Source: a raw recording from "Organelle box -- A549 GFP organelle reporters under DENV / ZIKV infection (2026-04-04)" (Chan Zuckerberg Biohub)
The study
Live A549 human lung adenocarcinoma cells, each well carrying one GFP-tagged organelle marker, were imaged in 3D on a spinning-disk confocal, uninfected or infected with Dengue or Zika virus. The collection covers seven markers, with generally one well per condition for each.

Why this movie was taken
It is one of nine uninfected control fields (well D4) for the PEX3 marker, for comparison with Dengue (D5) and Zika (D6) wells. Left panel: GFP-tagged PEX3, marking peroxisomes, as a maximum projection that may not span the whole cell depth, reduced in size and shown at gamma 0.7; the brightest parts can saturate. Right panel: label-free phase of the same field, one plane. There are five frames, at 0, 6, 12, 18 and 24 h after the first; filming began a few hours after virus was added to the infected wells. Scale is 0.352 µm per pixel; contrast is fixed across the PEX3 movies. Cells can move, divide or detach unseen between frames. Bleaching, drift and focus are uncorrected, and fields of one well may overlap. Nobody chose this field for what it shows.

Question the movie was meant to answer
Without virus, what do the number and shape of the cells and the amount and distribution of the peroxisome signal do over 24 h, if anything?

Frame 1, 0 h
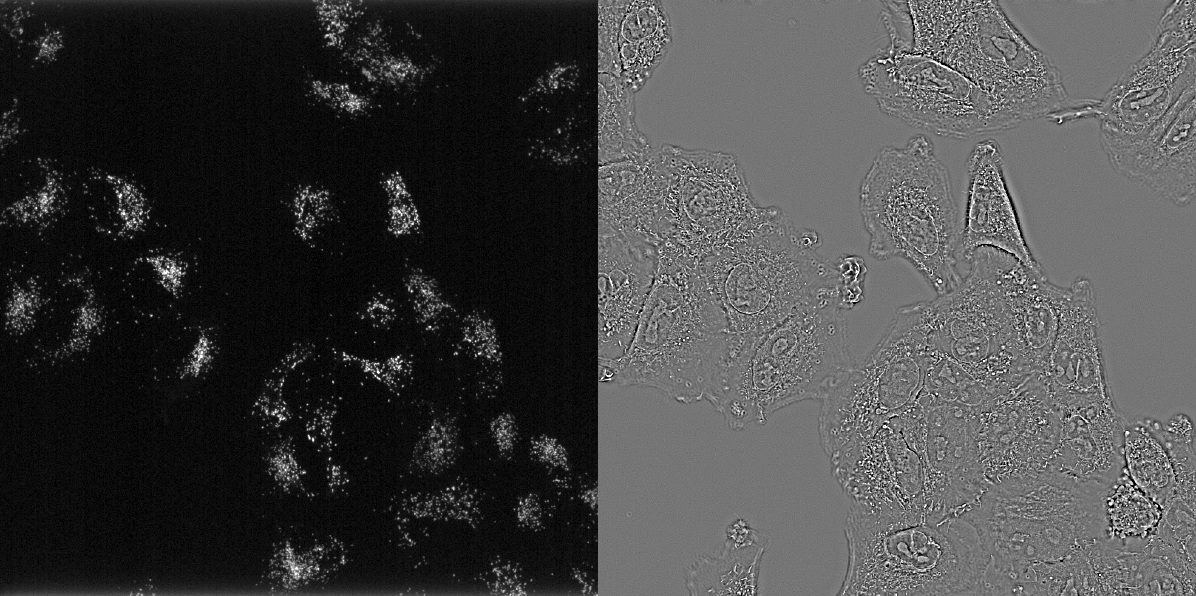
These A549 cells, epithelial cells from a human lung tumour, are growing as spread, adherent islands, with about a third of the substrate still bare and available for migration and division. Each carries GFP-tagged PEX3, a peroxisomal membrane protein that docks PEX19 as it delivers newly made membrane proteins. Peroxisomes oxidise very-long-chain fatty acids, help make ether lipids and handle hydrogen peroxide; they multiply by growth and fission, travel on microtubules and are removed by autophagy. They also host the antiviral adaptor MAVS, and in other studies flaviviruses reduced peroxisomes; their capsid binds PEX19, though with Zika capsid the loss did not need that binding [PMC8874546]. This uninfected field shows what growth and time alone do to them.

At the start, the peroxisomes are discrete puncta, dozens or more per cell, crowded beside or around the nucleus and sparse toward the thin margins. That fits the usual gathering of organelles near the microtubule-organising centre, though thicker central cytoplasm also stacks more puncta in projection. Clusters range from compact caps to loose arcs and differ in brightness, probably reflecting uneven expression, peroxisome number and cell depth. Most cells are flat with intact nuclei; one is narrow and triangular. One cell is rounded and covered in blebs, pressed against a thick oval neighbour, yet keeps a nucleus and many puncta; it may be dying, or respreading after division. Small granular bodies at island edges are probably cell remnants. No cell is clearly in mitosis.

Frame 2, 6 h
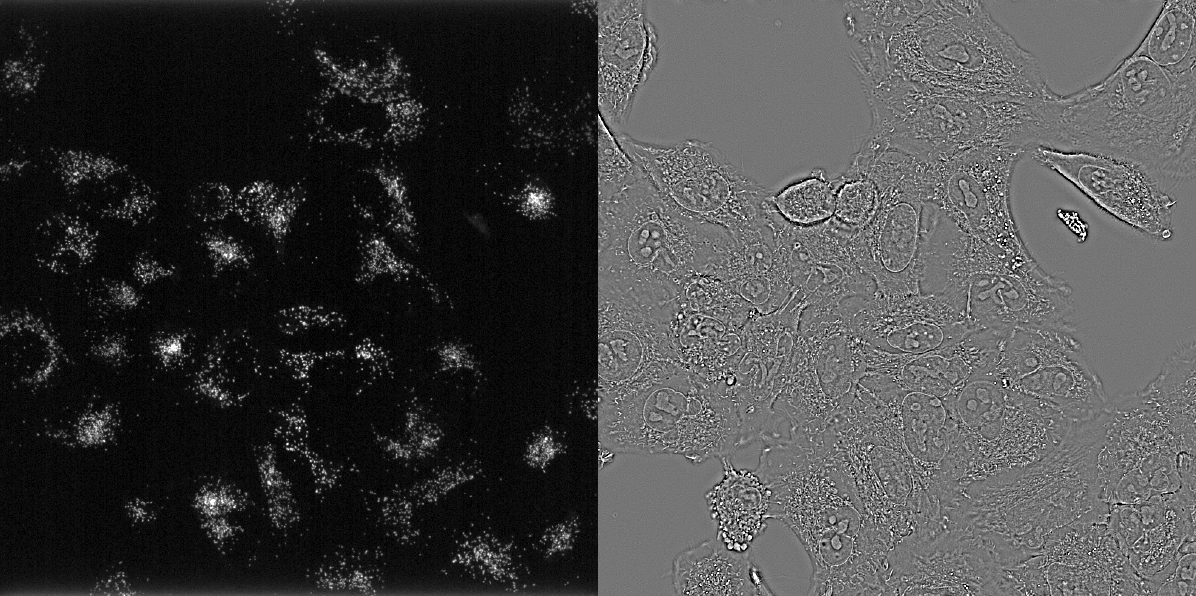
The separate islands have joined into a largely connected sheet, as A549 cells migrate and spread across the bare substrate and probably divide; bare area falls from about 35% to 21% of the field, so large gaps remain. More cells now occupy the field, though entry from outside could account for some, and six hours is too long to follow most individuals. Two rounded, touching cells at the edge of the sheet look like daughters just after mitosis. PEX3 puncta lie over both, sparser in one, as expected if peroxisomes are partitioned between daughters, though a neighbour's cluster adjoins the richer cell and the division itself went unseen.

Peroxisomes remain discrete, and clusters and puncta have multiplied in step with the covered area, so the extra PEX3 signal need not mean more peroxisomes per cell. Some cells gather them into a bright juxtanuclear focus, including the thick, spindle-shaped cell outside the sheet, while others spread them in loose arcs around the nucleus, probably through differing microtubule layout and cell thickness. The blebbed cell of 0 h is no longer recognisable. Another, tethered to neighbours by thin strands and still nucleated, has only a small, dim cluster; it may be dying, though rounding alone could look similar.

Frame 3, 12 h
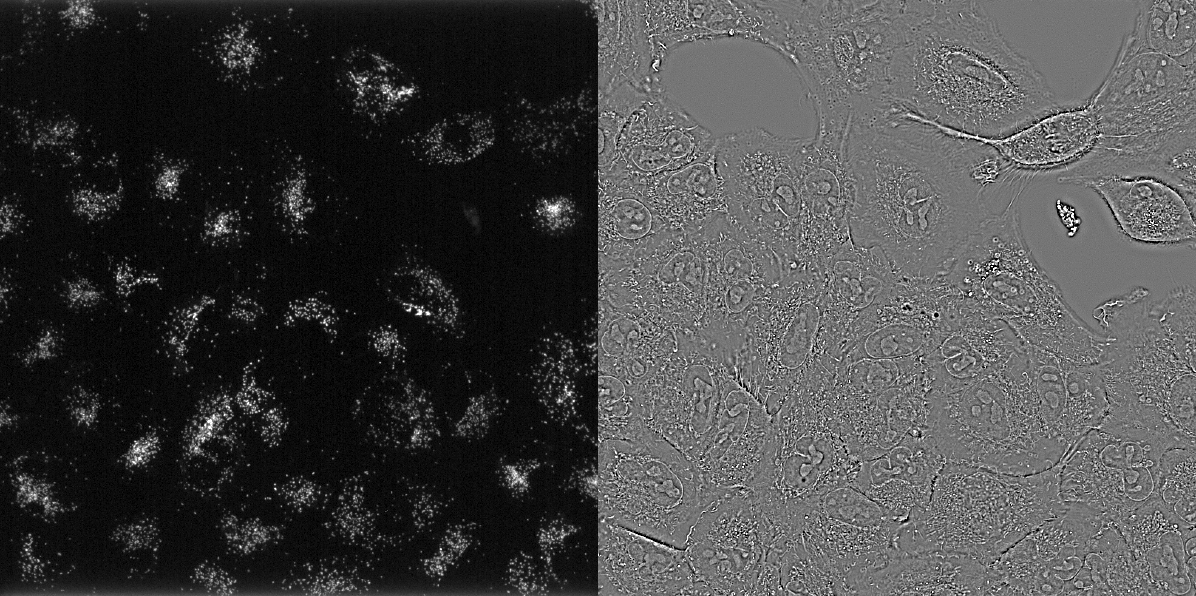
The cells are still expanding over bare substrate, which falls from about 21% to 8% of the field. They have closed the lower gaps and reduced the upper one to a smooth-edged oval hole between neighbours; a gap at the top edge and one beside the thick, spindle-shaped cell also persist. Nuclei are packed throughout the sheet, and some borders now show as sharp lines, probably where crowded cells press together or overlap. Between two gaps, a thick cell bears a long, thin process and fine filaments, probably retraction fibres left where adhesions release slowly as it moves or draws in. The blebbed cell seen at 6 h is gone, so it detached, moved or respread unseen. The rounded pair is no longer recognisable, which fits daughters flattening back into the sheet.

PEX3 still marks discrete peroxisomes clustered beside or around nuclei, with no general loss or shift to diffuse signal. Clusters are rearranged, at least partly because the cells moved. The thick, spindle-shaped cell, probably the one seen at 6 h, keeps its compact bright focus. Two other cells, the large one at the top with a single big nucleolus and one at the sheet's edge, contain unusually bright clumps. In other work excess PEX3 itself makes mammalian peroxisomes cluster and be removed by autophagy [PMC8147788], so the tag's expression is one possible cause. Such outliers arise here without virus.

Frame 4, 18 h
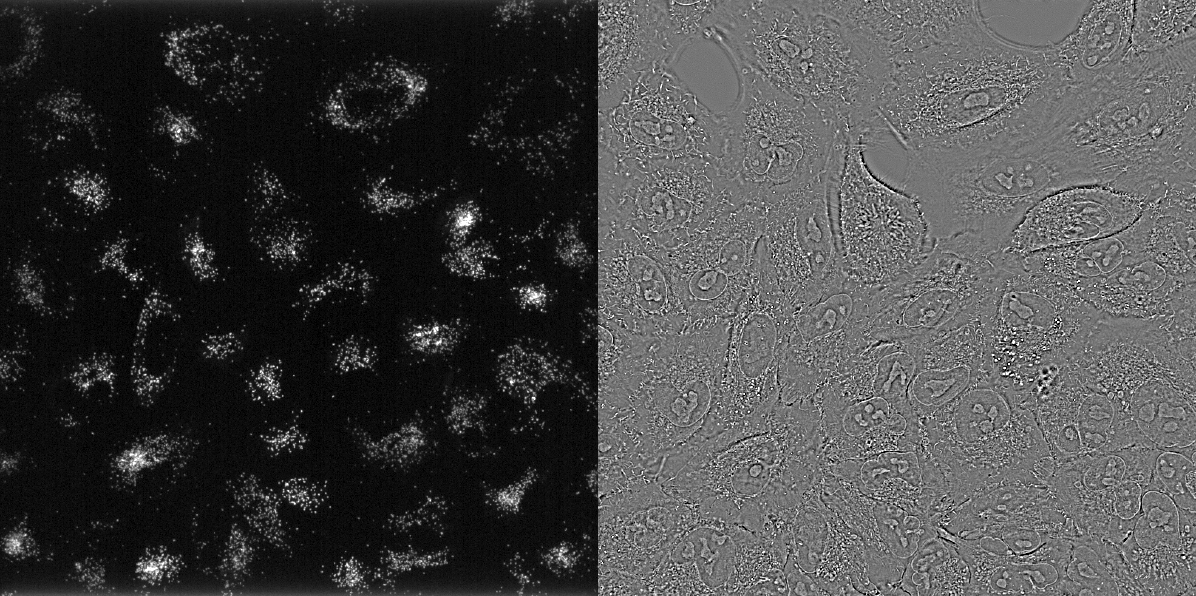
The sheet is now close to confluence, with only about 2% of the field bare: cells have filled most of the gap around the thick, spindle-shaped cell, and the oval hole has narrowed, probably as migrating neighbours extended lamellae into it. The gap at the top edge, open since the start, is shrinking too, so the layer is closing in on every side. Beside a last small space a teardrop-shaped cell has a strongly refractile edge, probably because it is thicker or is pulling its rear in. No cell is clearly in mitosis.

PEX3 remains in discrete puncta with no general loss. The thick, spindle-shaped cell, probably the one seen at 6 and 12 h and now enclosed by neighbours, still holds a bright focus. A flat cell near the top edge still spreads dim, sparse puncta widely, as the probable same cell did at 6 and 12 h. Such differences between cells therefore seem to last for hours, supporting cell shape or expression level as causes of apparent clustering. The large cell at the top, probably the same as at 12 h because it again has one big nucleolus, has its bright clumps largely replaced by a ring around the nucleus, suggesting that such clumping can be temporary. In the other clumped cell, if correctly matched, some bright streaks remain.

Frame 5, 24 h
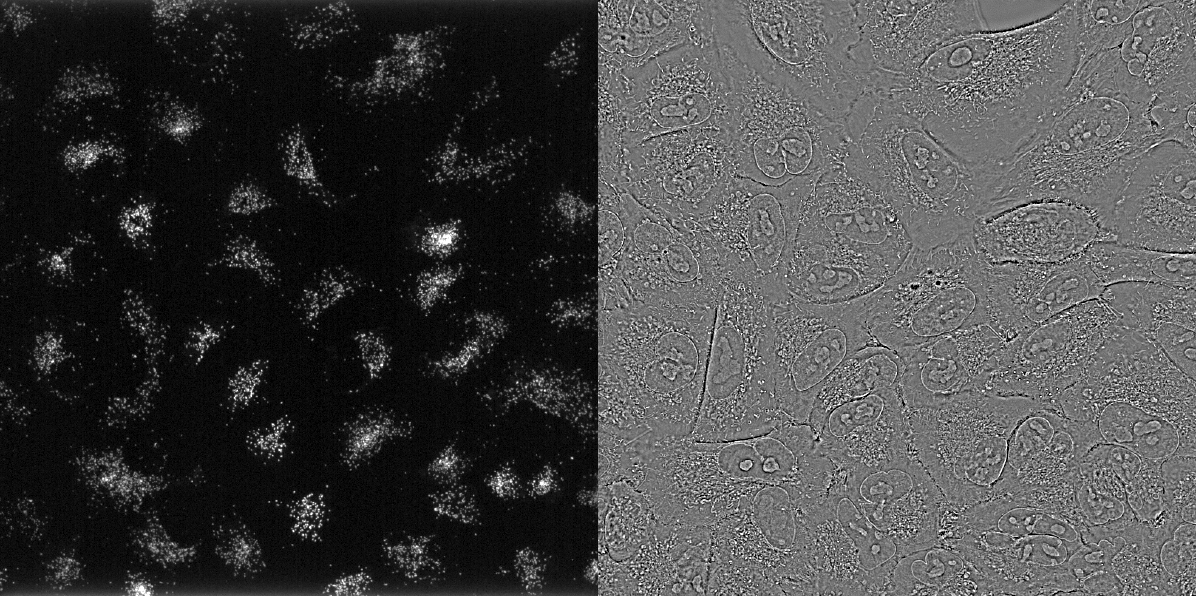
The cells have completed an almost continuous sheet: the oval hole and the gap beside the teardrop-shaped cell are covered, leaving a sliver of bare substrate at the top edge, under 1% of the field. Spreading neighbours probably sealed them. The teardrop-shaped cell is no longer recognisable and may have flattened as it joined in; near its place two similar nuclei lie within one outline, each with its own peroxisome cluster, so an unseen division is also possible. Sharp, often straight borders now separate many cells, consistent with crowding. The thick cell with a refractile margin persists and still overlies a bright peroxisome cluster.

PEX3 remains in discrete puncta. The large cell at the top, again with one big nucleolus, has traded its perinuclear ring for a cluster on one side of the nucleus, probably through microtubule-based repositioning. Elsewhere two compact clusters in adjoining cells lie near where one bright, tailed cluster was; the nuclei cannot be matched with confidence, so this could be division or movement. Over 24 h without virus, cells fill the substrate and peroxisomes rearrange repeatedly. Resolved puncta per covered area end within a few per cent of their starting value, and signal per covered area about a tenth lower, which bleaching or focus could explain, so there is no evident general loss; numbers per individual cell remain unmeasured.

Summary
These uninfected A549 cells behave as a growing, migrating epithelium, while their peroxisomes are continually repositioned inside them. At 0 h the cells form separate islands, with about 35% of the substrate bare. By 6 h the islands have largely merged, and a rounded pair suggests a recent division. Gaps shrink to about 21%, 8% and 2% of the field at 6, 12 and 18 h, and by 24 h the sheet is nearly complete, with sharp borders between many crowded cells. Remnants show that some cell damage or death occurs without virus; two blebbed cells, at 0 and 6 h, may have died or respread.

GFP-PEX3 marks discrete peroxisomes throughout, mostly gathered beside or around nuclei. Their arrangement varies between compact foci, arcs, rings and sparse scatter, and it changes between frames in some cells while lasting in others. In other work, peroxisomes move on microtubules [PMC5888202], multiply by growth and fission, and are removed by autophagy. Transport probably explains much of the rearrangement here, together with changes in cell shape. Biogenesis and division probably supply peroxisomes to the growing population, but six-hour intervals show neither process directly.

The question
The movie answers this largely at field level. Cell coverage rises from about 65% to over 99%, and visible nuclei, counted by eye, from about 30 to the mid-40s, although migration into the field may contribute alongside division. Cells go from spread islands with free margins to a packed sheet, and most stay flat.

PEX3-bearing clusters rise from about 31 to the low 40s, most of that by 6 h, and resolved puncta rise by about half, in step with coverage: puncta per covered area stay within about 3% in all frames. Signal per covered area ends about 13% lower, small enough for bleaching or focus to explain. The signal stays punctate, with repeated rearrangement but no evident general loss or consistent shift in position. Two other fields of the same well also fill in without a sustained fall in puncta per covered area. Number and signal in individual cells remain unresolved without cell segmentation, given partial-depth projection, crowding and saturation. Fields of one well cannot stand for the condition.

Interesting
1. Cell thickness alone does not explain bright peroxisome clusters. A refractile, spindle-shaped cell, probably the same one, holds a bright compact cluster at 6, 12, 18 and 24 h, but the tailed cell at 12 h and the teardrop-shaped cell at 18 h have dimmer, more dispersed puncta. A flat cell keeps sparse, mostly dim puncta over the same period, so these differences last for hours. Expression level or microtubule layout may differ. Moderately sure; full z-stacks with tubulin and endogenous PMP70 staining would test this.

2. Peroxisomes in the large upper cell pass from bright clumps (12 h) to a perinuclear ring (18 h) to a one-sided cluster (24 h). Its single big nucleolus makes its identity likely, from 0 h onward. A reorienting microtubule array could do this, and excess PEX3, which clusters peroxisomes in other mammalian cells [PMC8147788], could explain the clumps. The mechanism is a guess; imaging every few minutes with a centrosome marker, with and without nocodazole, would test it.

3. A remnant beside the sheet carries faint, diffuse signal at 6 and 12 h rather than puncta. It could be autofluorescence or GFP released from damaged peroxisomes, and it could mimic peroxisome loss in infected wells. The overlap is fairly clear, its cause unknown; untagged cells and a death dye would separate these.

